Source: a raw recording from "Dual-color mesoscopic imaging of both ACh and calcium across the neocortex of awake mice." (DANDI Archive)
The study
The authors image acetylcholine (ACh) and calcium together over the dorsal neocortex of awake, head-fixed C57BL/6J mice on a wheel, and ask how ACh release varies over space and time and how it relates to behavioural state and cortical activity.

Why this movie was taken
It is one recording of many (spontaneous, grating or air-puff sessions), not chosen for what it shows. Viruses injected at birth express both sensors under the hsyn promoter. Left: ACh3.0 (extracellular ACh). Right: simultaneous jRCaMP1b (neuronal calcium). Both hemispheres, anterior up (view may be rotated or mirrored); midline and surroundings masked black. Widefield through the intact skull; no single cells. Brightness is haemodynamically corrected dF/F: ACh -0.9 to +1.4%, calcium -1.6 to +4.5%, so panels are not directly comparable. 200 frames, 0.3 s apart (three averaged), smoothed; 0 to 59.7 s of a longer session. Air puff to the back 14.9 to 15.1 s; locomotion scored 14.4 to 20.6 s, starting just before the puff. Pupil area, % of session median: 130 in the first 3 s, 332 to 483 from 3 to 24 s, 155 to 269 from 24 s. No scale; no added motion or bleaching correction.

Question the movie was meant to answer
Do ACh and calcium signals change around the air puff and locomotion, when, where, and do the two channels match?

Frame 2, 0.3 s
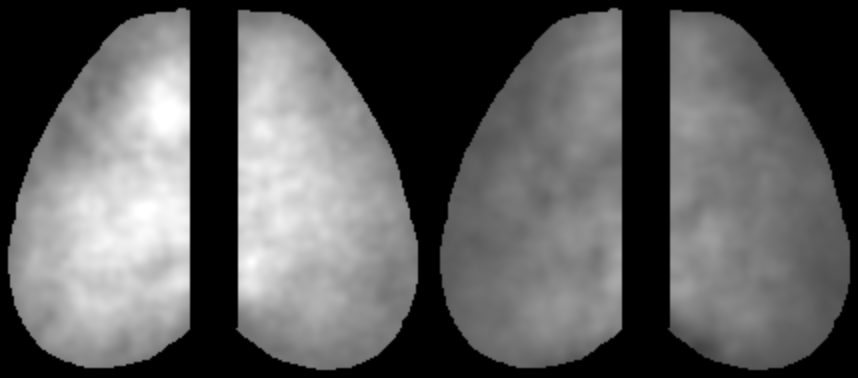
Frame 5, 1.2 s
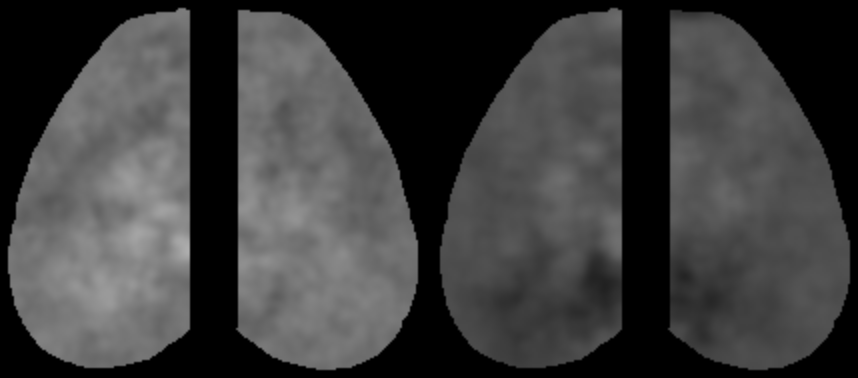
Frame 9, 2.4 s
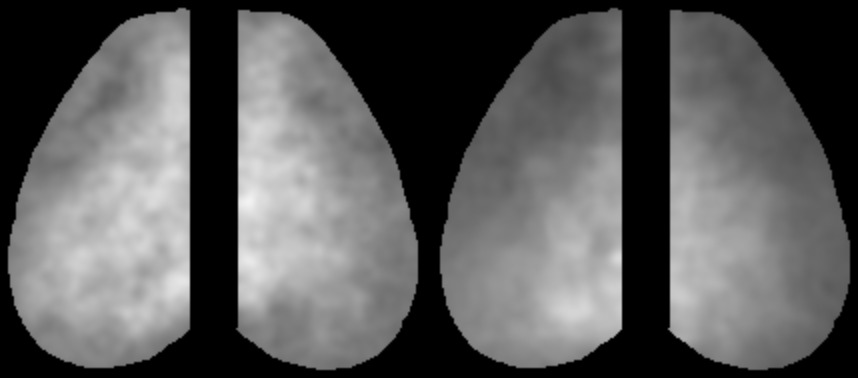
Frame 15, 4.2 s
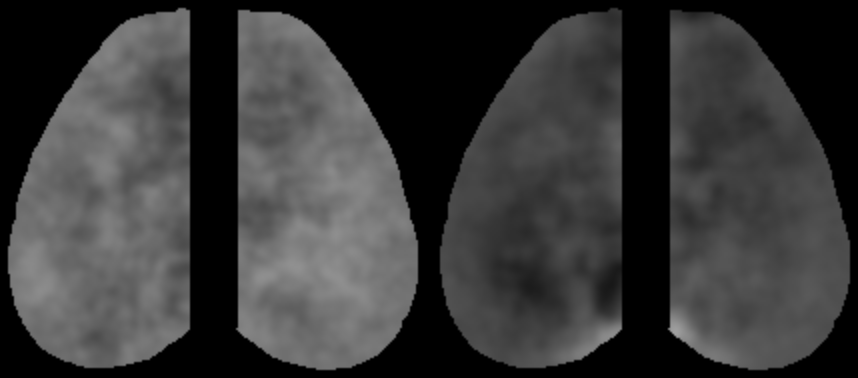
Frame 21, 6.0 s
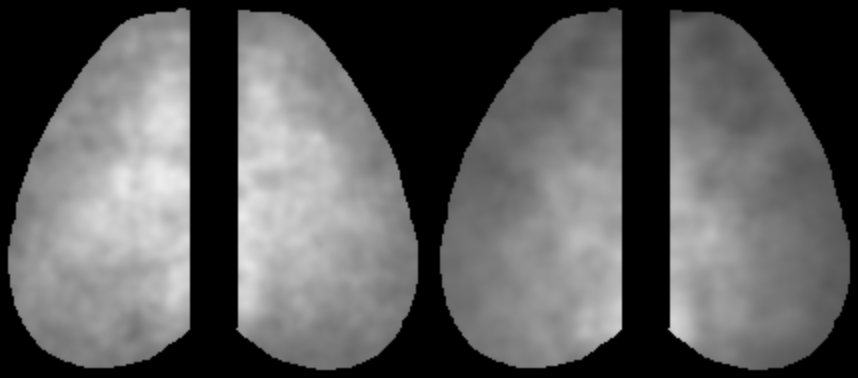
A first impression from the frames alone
Calcium recruited per acetylcholine burst may scale with the pupil state, not with acetylcholine size. Seen: at 52.8 s ACh3.0 reaches its display ceiling over a large area while jRCaMP1b reaches only about +1%. At 9.9 s a smaller ACh area goes with 3 to 4% calcium. In the notes the ratio is about 1.5 to 2 at 0.3 s (pupil 130%), 4 to 5 at 9.9 and 15.0 s (pupil above 330%), and about 1 or less at 32.7 and 52.8 s (pupil 155 to 269%). The background gives the pupil ranges. Inference: cortical recruitability, perhaps set by noradrenergic or thalamic tone, could act as a separate gain on the same cholinergic pulse. There are few events, the ceiling clips the measurement, and order in the session is confounded with pupil.

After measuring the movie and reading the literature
Pupil is larger after calcium-rich cortical bursts
In mouse cortex, similar acetylcholine surges came with very different amounts of nerve-cell calcium; in five of six one-minute recordings that difference went better with the pupil size afterwards than beforehand, so the data do not support a large pupil as the cause, although 3-second pupil averages cannot rule it out.

What could not be tested comes first. The pupil is supplied only as 3-s means, facial movement and the 395 nm channel are absent, and no ligand-insensitive sensor exists here. Cause and mechanism, including noradrenergic or thalamic tone, are therefore untested.

What is seen: cortical bursts raise acetylcholine and calcium together, but the exchange rate is not fixed. At 52.8 s acetylcholine rose 1.36% and calcium 1.4%; at 15.0 s, 0.93% and 3.9%. A lateral region gives the same ratios, so the display ceiling is not the reason; a frontal region shows little of this spread, so the claim is limited to parietal and lateral cortex.

The proposed cause is not supported. A burst at 2.7 s, left out of the first reading, has a ratio of 2.7 in the 130% pupil bin, and one at 38.1 s has 2.7 at 204%. In the same mouse, ratios of 2.5 to 3.1 occur at pupils of 36 to 65% of the session median.

Timing is the best available test. Across six movies from four mice, the ratio has little relation to the pupil bin before (rho 0.10, shift P 0.15, n 103) but a clearer one to the bin after (0.42, P 0.002, n 101). The following bin wins in 5 of 6 movies. Resampling whole movies keeps the difference above zero in all six variants tried, including one that takes calcium and acetylcholine from the same frame. Since three movies share a mouse, this is not six independent animals.

Evidence the other way: in rec_16120124 preceding and following pupil are equally good; in the seven largest bursts of that movie and of the main one, the preceding pupil gives 0.72 and 0.64; bursts late in a bin give 0.30 (n 28). A modest gain by prior state is thus not excluded, only not shown. In the main movie time and pre-burst calcium also go with the ratio.

The favoured account, at about 60%, is that calcium-rich bursts are larger or longer arousal events and the pupil is larger with and after them. It fits twitches followed by scaled dilations, the nearest paper opened, neuromodulatory axons leading the pupil, and acetylcholine leading the pupil. The source paper could not be read.

What may be left as new is narrow: later pupil goes with the calcium increment more than the acetylcholine increment in 6 of 6 movies at one threshold and 5 of 6 at another. Selecting bursts by acetylcholine size could cause this, and in the main movie acetylcholine tracks later pupil too (0.62).

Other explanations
1. Prior pupil-linked state (noradrenergic or thalamic tone) is a gain. FOR: selected bursts of the first reader; preceding-bin rho 0.64 and 0.72 in the 7 largest bursts of main and rec_16120124; 0.30 for bursts late in their bin; large half 0.15, P 0.10. AGAINST: pooled rho 0.10; -0.10 once following pupil is controlled; the other four movies -0.30 to 0.18 for the largest bursts (peak measure); counterexample at 2.7 s; high ratios at small pupil in the same mouse. About 17%; tone itself untested.

2. ACh and calcium are parallel, partly independent outputs of one event and the ratio just reports calcium. FOR: calcium increment alone tracks following pupil about as well as the ratio (0.52 vs 0.50, n 55). This is compatible with the favoured account; a multiplicative gain is not shown by either.

3. Time in clip, pre-burst calcium or drift. FOR: in main, ratio vs time -0.54, vs pre-burst calcium 0.60. AGAINST: following pupil stays 0.45 with time, pre-burst calcium and ACh size removed. About 13%.

4. Ceiling, motion, vessel or haemodynamic residue. AGAINST the first three: checks. Haemodynamic residue is untested. About 10%.

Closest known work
Nearest opened: PMC13326863 (passages): spontaneous whisker twitches are followed by pupil dilation peaking about 0.5 s later, scaled to movement size (R 0.25). Same: event first, graded pupil after. Differs: no ACh sensor and no calcium/ACh ratio. Left as new: only that the calcium part of joint bursts carries the later-pupil relation better than the ACh part, pooled.
- PMC5105162 (passages): noradrenergic and cholinergic axon activity precedes dilation. Differs: axons, no simultaneous local calcium.
- PMC13251989 (passages): cortical ACh leads pupil and follows facial twitches. Differs: ACh photometry, no calcium ratio in the passages read.
- PMC8853659 (passages): human MEG power changes lead pupil by about 0.2 to 0.8 s. Differs: species and signal.
- PMC11281783 (passages): cholinergic axon stimulation alone did not drive visual cortical neurons. Differs: no pupil-dependent ratio.
- PMC10238096 (passages): cholinergic and noradrenergic axons track pupil and face; cites Lohani 2022.

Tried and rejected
- Ceiling as cause of low ratios: lateral ROI and clip fractions.
- Motion/vessel artefact at 52.8 s: not supported.
- Same-bin pupil (rho 0.28, p 0.003) as evidence for gain: rejected, the bin mixes before and after.
- Window bias, because calcium peak was taken over four frames: same-frame calcium gives the same order (0.11 vs 0.36 and 0.16 vs 0.49).
- Processing as cause: three-frame averaging, smoothing and ceiling cannot easily create a before/after difference, but the 3-s pupil means limit its resolution, and the excerpts of one minute give few bursts; haemodynamic correction is unchecked.
- Absolute pupil across sessions is only supporting (each is % of its own median).
- Could not run: full-rate pupil, face motion, 395 nm, unclipped sessions, insensitive sensor.

